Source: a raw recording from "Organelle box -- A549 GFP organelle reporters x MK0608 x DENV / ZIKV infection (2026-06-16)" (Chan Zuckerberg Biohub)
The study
Live A549 human lung adenocarcinoma cells, each well with one GFP organelle marker and one mCherry virus reporter, are filmed in 3D on a spinning-disk confocal, with or without dengue or Zika virus, and with the replication inhibitor MK-0608 or its solvent DMSO.

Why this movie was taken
It is one of 16 fields of well C5 (Zika virus plus DMSO vehicle, no antiviral); fields may overlap and are not independent replicates. Companion wells are uninfected and/or given 30 µM MK-0608. Top left: GFP-TOMM20, mitochondrial outer membrane. Top right: label-free phase, one plane. Bottom left: mCherry pAL17, a Zika translocation sensor; from general knowledge, not the record, such sensors sit in the endoplasmic reticulum and are designed to enter the nucleus when cut by viral protease. Bottom right: merge, GFP green, mCherry magenta. Four frames at 0, 6, 12 and 18 h after the first; virus was added a few hours before filming, dose not given. 0.353 µm per pixel. GFP is a maximum projection that may miss part of the cell depth; gamma 0.7, bright parts can saturate; no bleaching, drift or focus correction. Cells can move, divide or detach unseen between frames.

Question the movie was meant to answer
Do the sensor's location and the mitochondria's shape and distribution change over 18 h in virus-exposed cells without antiviral, and in which cells?

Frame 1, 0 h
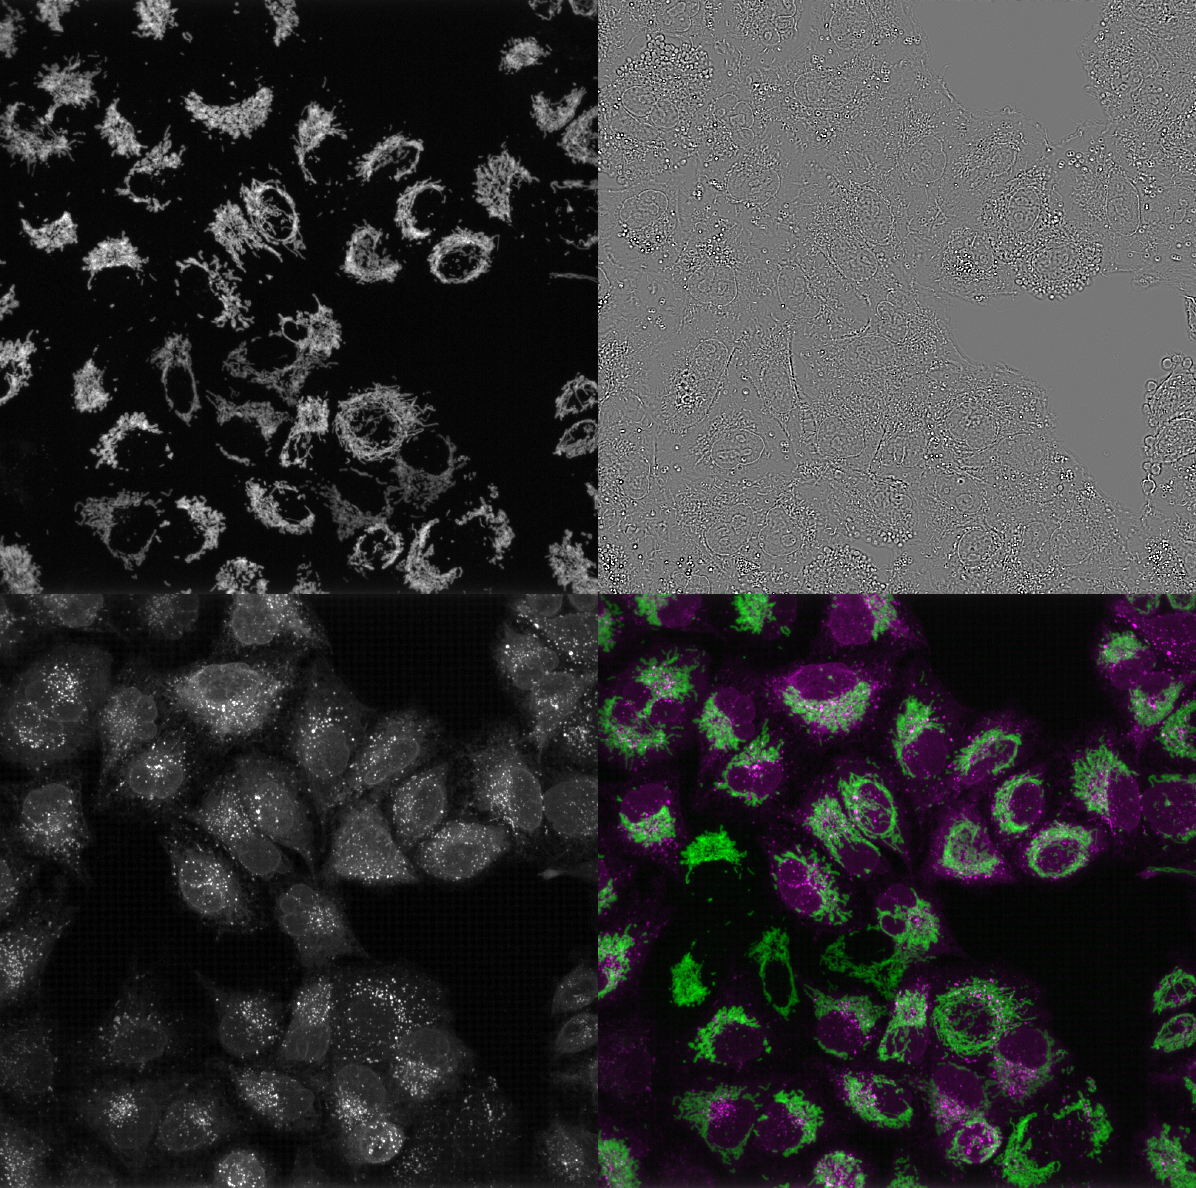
These A549 lung epithelial cells carry two reporters: GFP-TOMM20 marks the mitochondrial outer membrane, and pAL17 should report Zika protease activity. Flaviviruses translate their genome at the endoplasmic reticulum (ER) as one polyprotein, which viral NS2B-NS3 protease cuts on the cytosolic side. A sensor of this type normally stays on the ER until that protease frees its fluorescent protein to enter the nucleus, as shown for a similar dengue reporter [PMC9640912]. Zika also remodels ER membranes and, in other studies, alters mitochondrial fission and fusion, so the film asks whether both changes arise in the same cells. With only DMSO present, replication is unrestrained.

A few hours after virus addition, most cells look well spread, and their mitochondria form threadlike networks that ring the nucleus or cap one side of it, with shorter pieces in some cells. The sensor gives a diffuse cytoplasmic signal, thin rims around many nuclei as expected for an ER and nuclear-envelope protein, and bright perinuclear puncta, possibly lysosomes or aggregates. Many nuclei already show modest mCherry, but uninfected wells look the same at this time, so it is the resting baseline (sensor above or below the nucleus, or some free mCherry) and need not mean cleavage. Several nuclei are already lobed, also as in uninfected wells. A few TOMM20-positive cells have almost no sensor and cannot report infection. Nothing here yet identifies infected cells.

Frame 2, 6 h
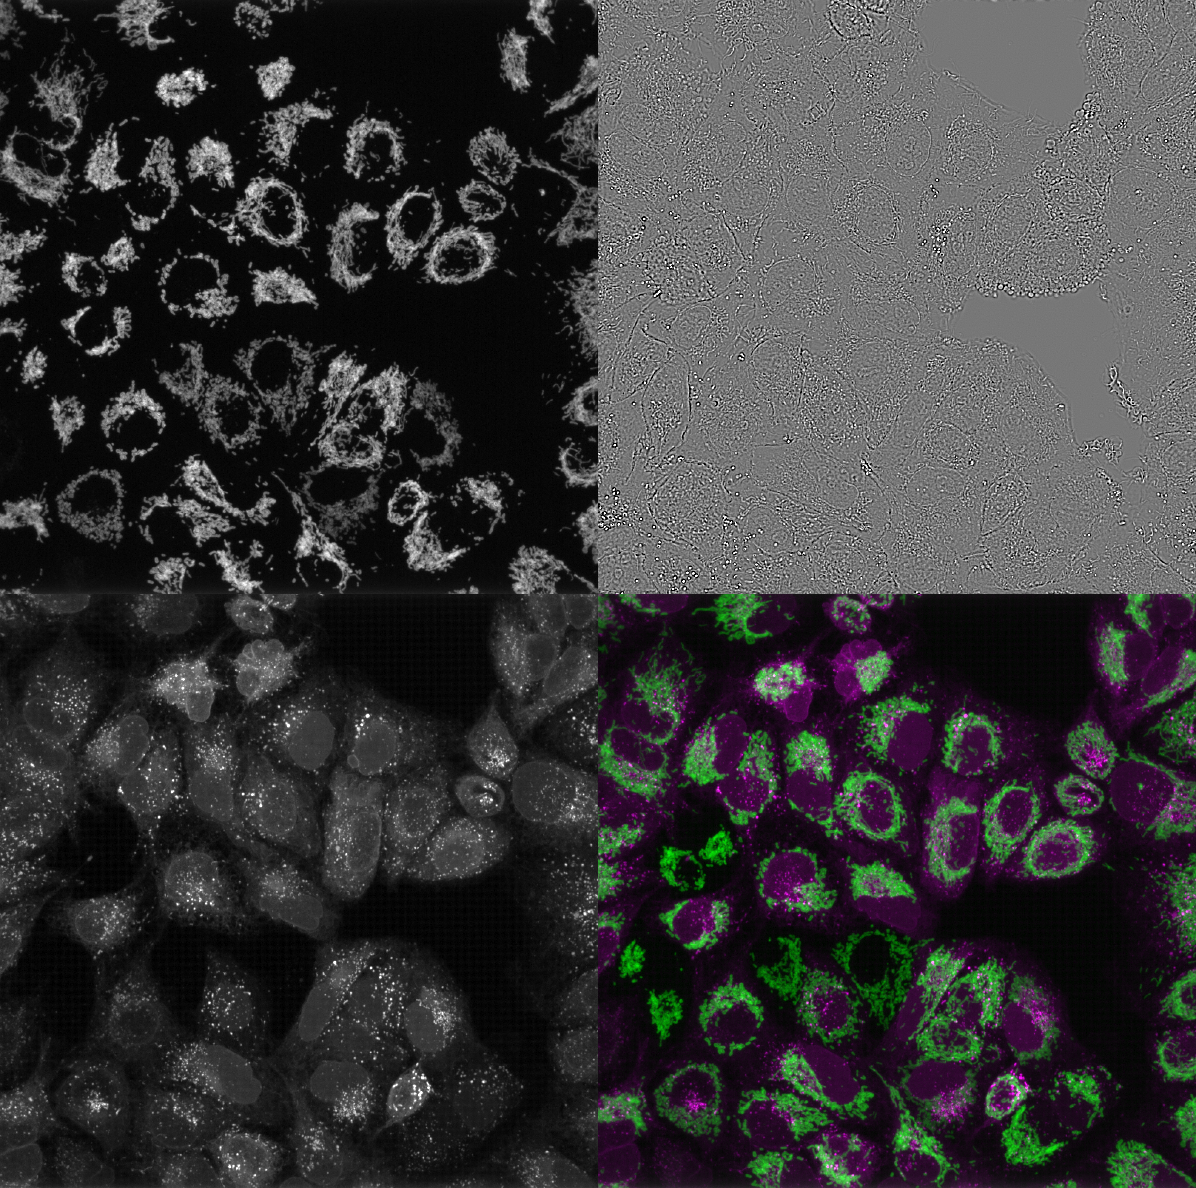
The first cells are probably starting to release the sensor. About eight nuclei, mostly central and lower-central, have turned smooth and evenly filled with mCherry, losing the mottled look of 0 h, though they are only slightly brighter than before and their perinuclear puncta persist. Uninfected wells show almost no such nuclei, so this is more than the resting baseline. It fits a small early group in which NS2B-NS3 has begun to cut; in A549 cells with a similar Zika reporter, nuclear entry was first seen 8 to 9.5 h after high-dose infection [PMC5850402]. Most cells have not followed.

Mitochondria have changed little across the field as a whole. Separate rods and granules surround some nuclei, especially left of centre and in the crowded lower half, suggesting that fission outpaces fusion there, but the average shape of separate pieces is close to that at 0 h. Cells beside the open gap, including one that kept its place, still have long filaments ringing the nucleus. Early infection could cause the local shortening, but crowding, cell-cycle stage or light stress would look similar, and some sensor-poor cells with short mitochondria cannot be read.

The cells remain motile and narrow the gap. Where one cell had a single large nucleus at the gap edge, two nuclei with separate mitochondrial networks now lie side by side, probably after division. Most other cells cannot be matched confidently across six hours.

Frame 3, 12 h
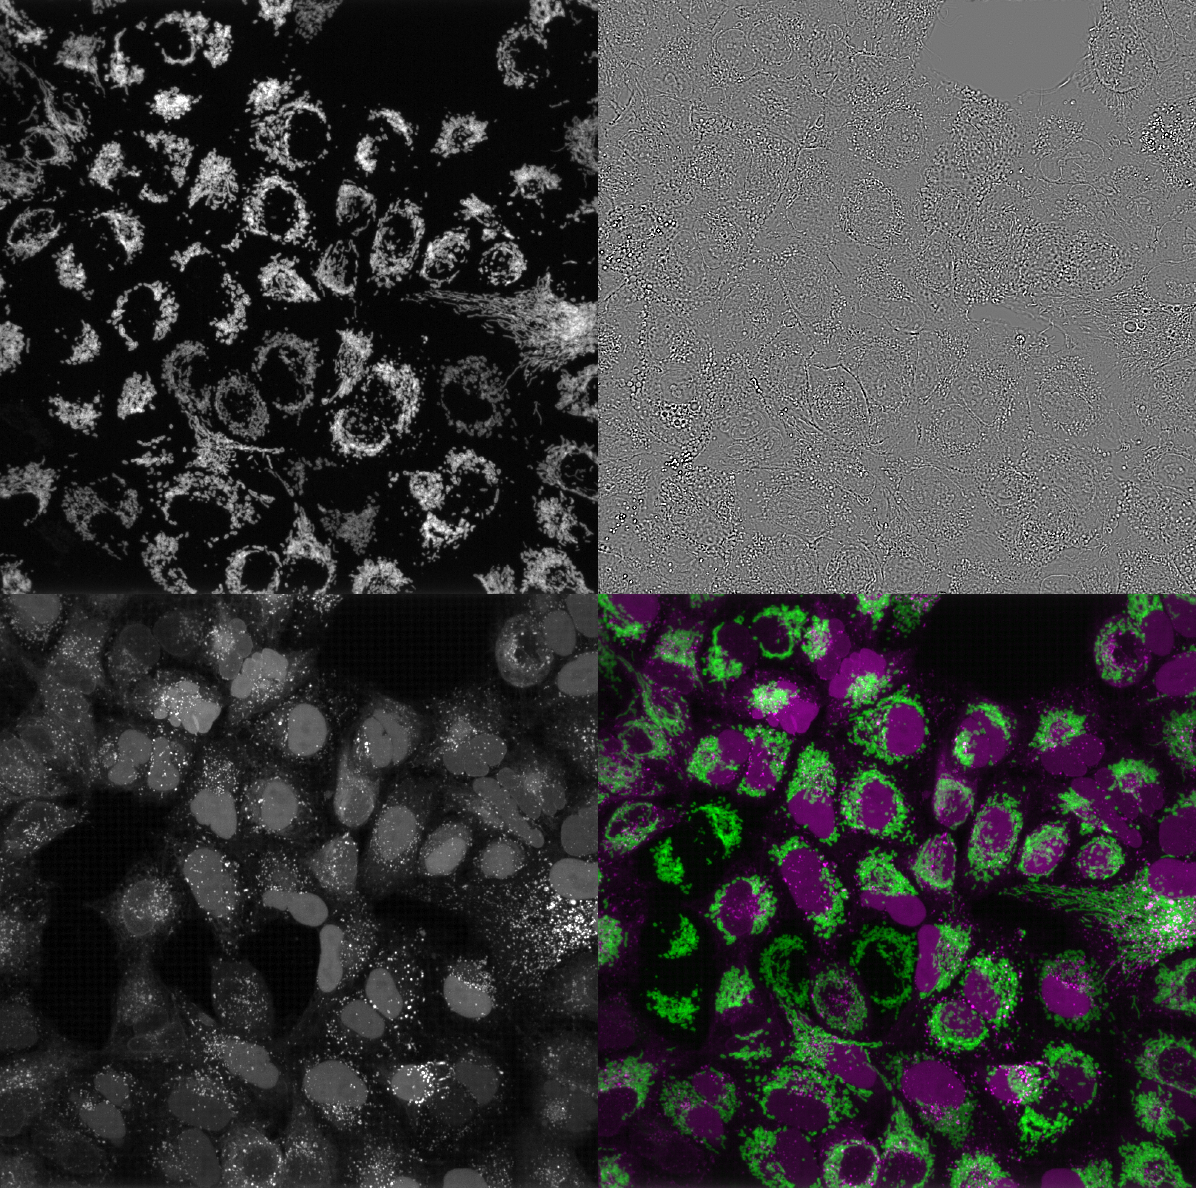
Viral protease is now probably active in much of the field: many cells have moved sensor mCherry into the nucleus, which stands out smooth and bright while the surrounding cytoplasm dims. That contrast exceeds the 0 h and 6 h baseline, and the opposite changes favour redistribution over brighter expression or a focus shift. It fits release of mCherry from the ER once enough NS2B-NS3 has accumulated. Several sensor-positive cells on the left still have no clear nuclear gain, so infection or its timing differs between cells.

Mitochondria have fragmented further. A cell near the centre that held its place had a filamentous ring at 6 h; now short rods and granules surround its brightened nucleus. Conversely, filamentous cells at the upper left lack bright nuclei, although some bright nuclei still have elongated mitochondria nearby. The two changes therefore overlap without matching perfectly, and sensor-poor cells with short mitochondria remain unreadable. A spread cell with long mitochondria and many sensor puncta now reaches into the shrinking gap; its nucleus cannot be assigned confidently.

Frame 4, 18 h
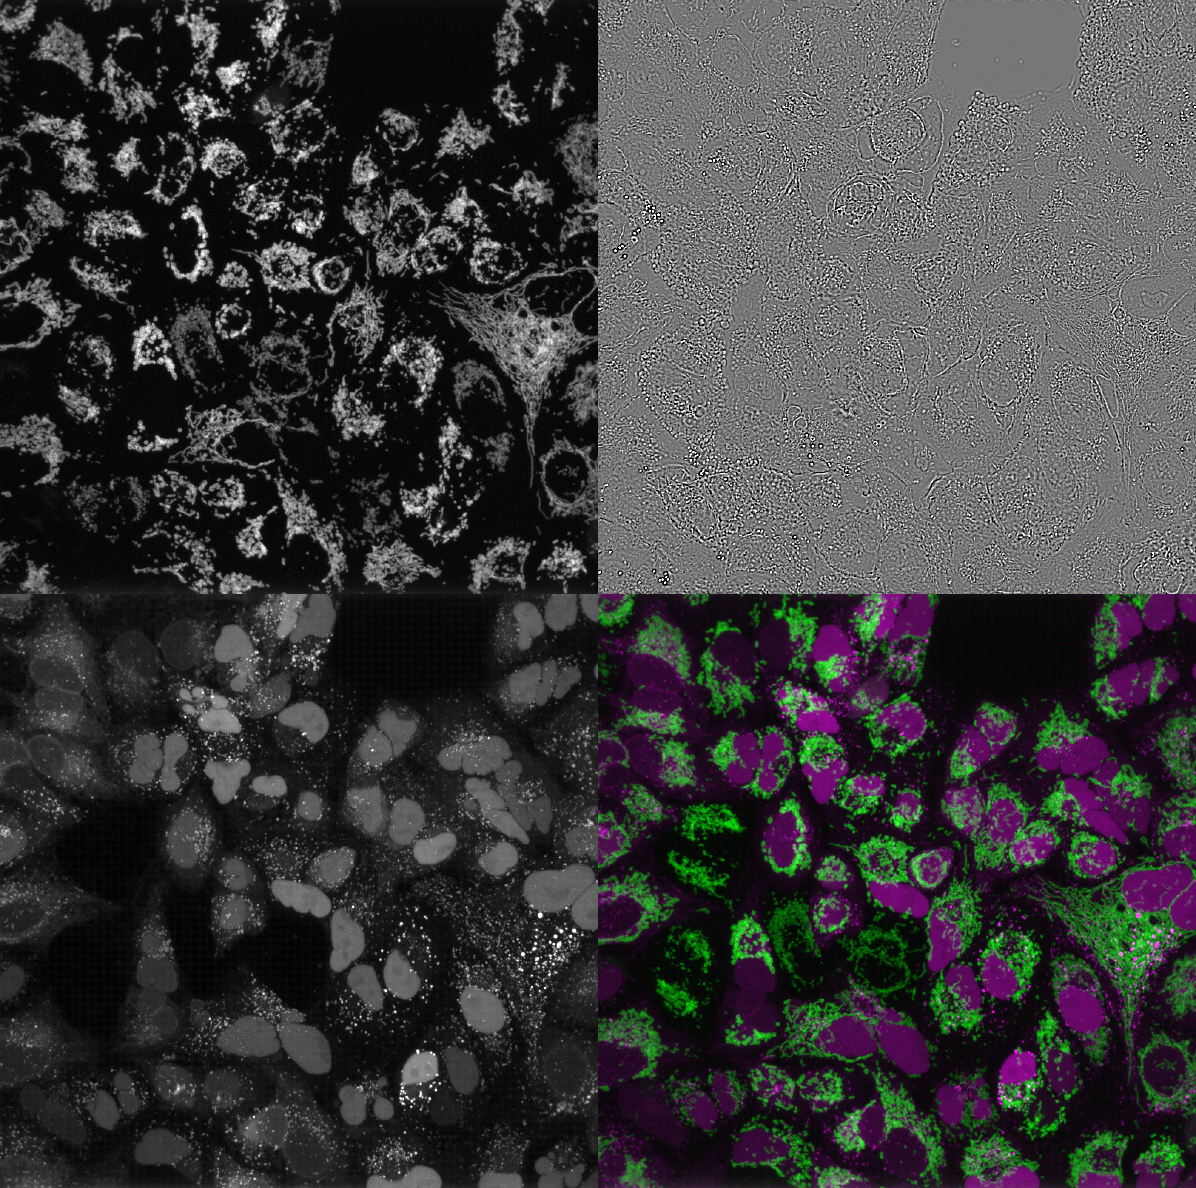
Protease-driven sensor release continues: across the centre and right, nuclei stand out more sharply than at 12 h, mainly because the surrounding cytoplasm has dimmed further while many nuclei hold or gain mCherry. The cell with the brightest puncta near the lower centre, whose nucleus was already filled at 12 h, has gained still more. Spread cells at the left still show little nuclear gain. Uninfected wells show no such filling even now, and in infected wells with MK-0608 it starts later and covers less, so the signal depends on infection and is delayed by blocking replication.

Many bright nuclei are indented or lobed, but lobed nuclei were present at 0 h and occur in uninfected wells, and a filled nucleus simply shows its outline better. Zika builds replication factories beside the nucleus [PMC5915449]; whether they press on it here is a guess.

Mitochondria now diverge between cells. Many cells keep separate granules, some ring-like, which may mean swelling as well as fission, yet pieces across the field are no rounder or thicker on average than at 12 h, and a minority of uninfected cells look similar. The spread cell at the right keeps long filaments that overlie two closely paired bright nuclei, at least one probably its own, and another long network adjoins bright nuclei at the lower centre. Sensor release therefore probably does not require fragmentation; elsewhere Zika has been linked to both fission and elongation, depending on cell type, and dengue to elongation [PMC10539660]. A sensor-poor cell also has filaments. The layer remains largely intact, without widespread detachment.

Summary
Zika polyprotein is made at the ER and cut by NS2B-NS3; the pAL17 sensor should turn that cutting into nuclear mCherry. At 0 h most A549 cells had threadlike TOMM20 networks around or beside the nucleus, and sensor in diffuse cytoplasmic signal, nuclear rims and perinuclear puncta, with the same modest nuclear signal as uninfected wells. By 6 h about eight nuclei had become smoothly filled, an early and still faint sign of release, while mitochondria had shortened only in some cells. By 12 h many nuclei outshone a dimming cytoplasm, with nuclear mCherry roughly doubled, and mitochondria were more granular, including in a central cell that had been filamentous at 6 h. By 18 h the nuclear contrast had grown further; granular mitochondria persisted, some ring-like, without becoming rounder on average. Responses stayed uneven: several left-hand cells gained little nuclear sensor, while a spread right-hand cell kept long mitochondria over bright nuclei, at least one probably its own. Cells kept moving and narrowed the open gap, and the layer remained largely intact, so the organelle changes preceded any widespread detachment.

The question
Yes for the sensor, in part for the mitochondria. Sensor relocates in a few cells by 6 h and in many by 12 and 18 h, mainly in the centre and right of the field. Brightly filled nuclei covered about 6% of cell area at 12 h and 7% at 18 h, with similar values in another field of this well. They were absent in the uninfected fields examined, and in two fields with MK-0608 they covered under 1% at 12 h and about 1 to 6% at 18 h. Relocation therefore depends on infection and is delayed, not abolished, by blocking replication, although each condition is a single well.

Mitochondria become shorter and rounder in many cells, chiefly between 6 and 12 h. The average change is modest in this field and clearer in another field of the well; uninfected fields show no such trend, and the MK-0608 fields shift later. This points to an infection effect, but it overlaps with sensor release without matching it cell by cell. Six-hour gaps prevent tracking most cells, sensor-poor cells are unreadable, and nothing independently marks infection.

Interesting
1. Many sensor-bright nuclei are indented, lobed or closely paired at 12 to 18 h, but lobed nuclei were already present at 0 h and occur in uninfected wells. Perinuclear replication compartments may add to this, or filled nuclei may just show their outline better. The shapes are certain, any increase is not. Test: stain dsRNA/NS3, lamin and DNA, and compare crowding-matched uninfected and MK-0608 cells.

2. The spread right-hand cell keeps long mitochondria and abundant sensor puncta at 12 and 18 h, beneath or beside two bright nuclei. It may resist fission, or infection may favour elongation in some cells. Confidence is low, as this is one cell. Test: film every 15 to 30 minutes, then stain NS3 and phosphorylated DRP1.

3. Cells with little nuclear sensor cluster at the left, whereas responders dominate the centre and right. Local spread, uneven initial infection or differing sensor expression could explain this. The pattern is moderately clear in this field, its cause unknown. Test: stitch fields without counting overlaps twice, map nuclear-to-cytoplasmic mCherry against viral staining, and block spread with neutralising antibody after entry.

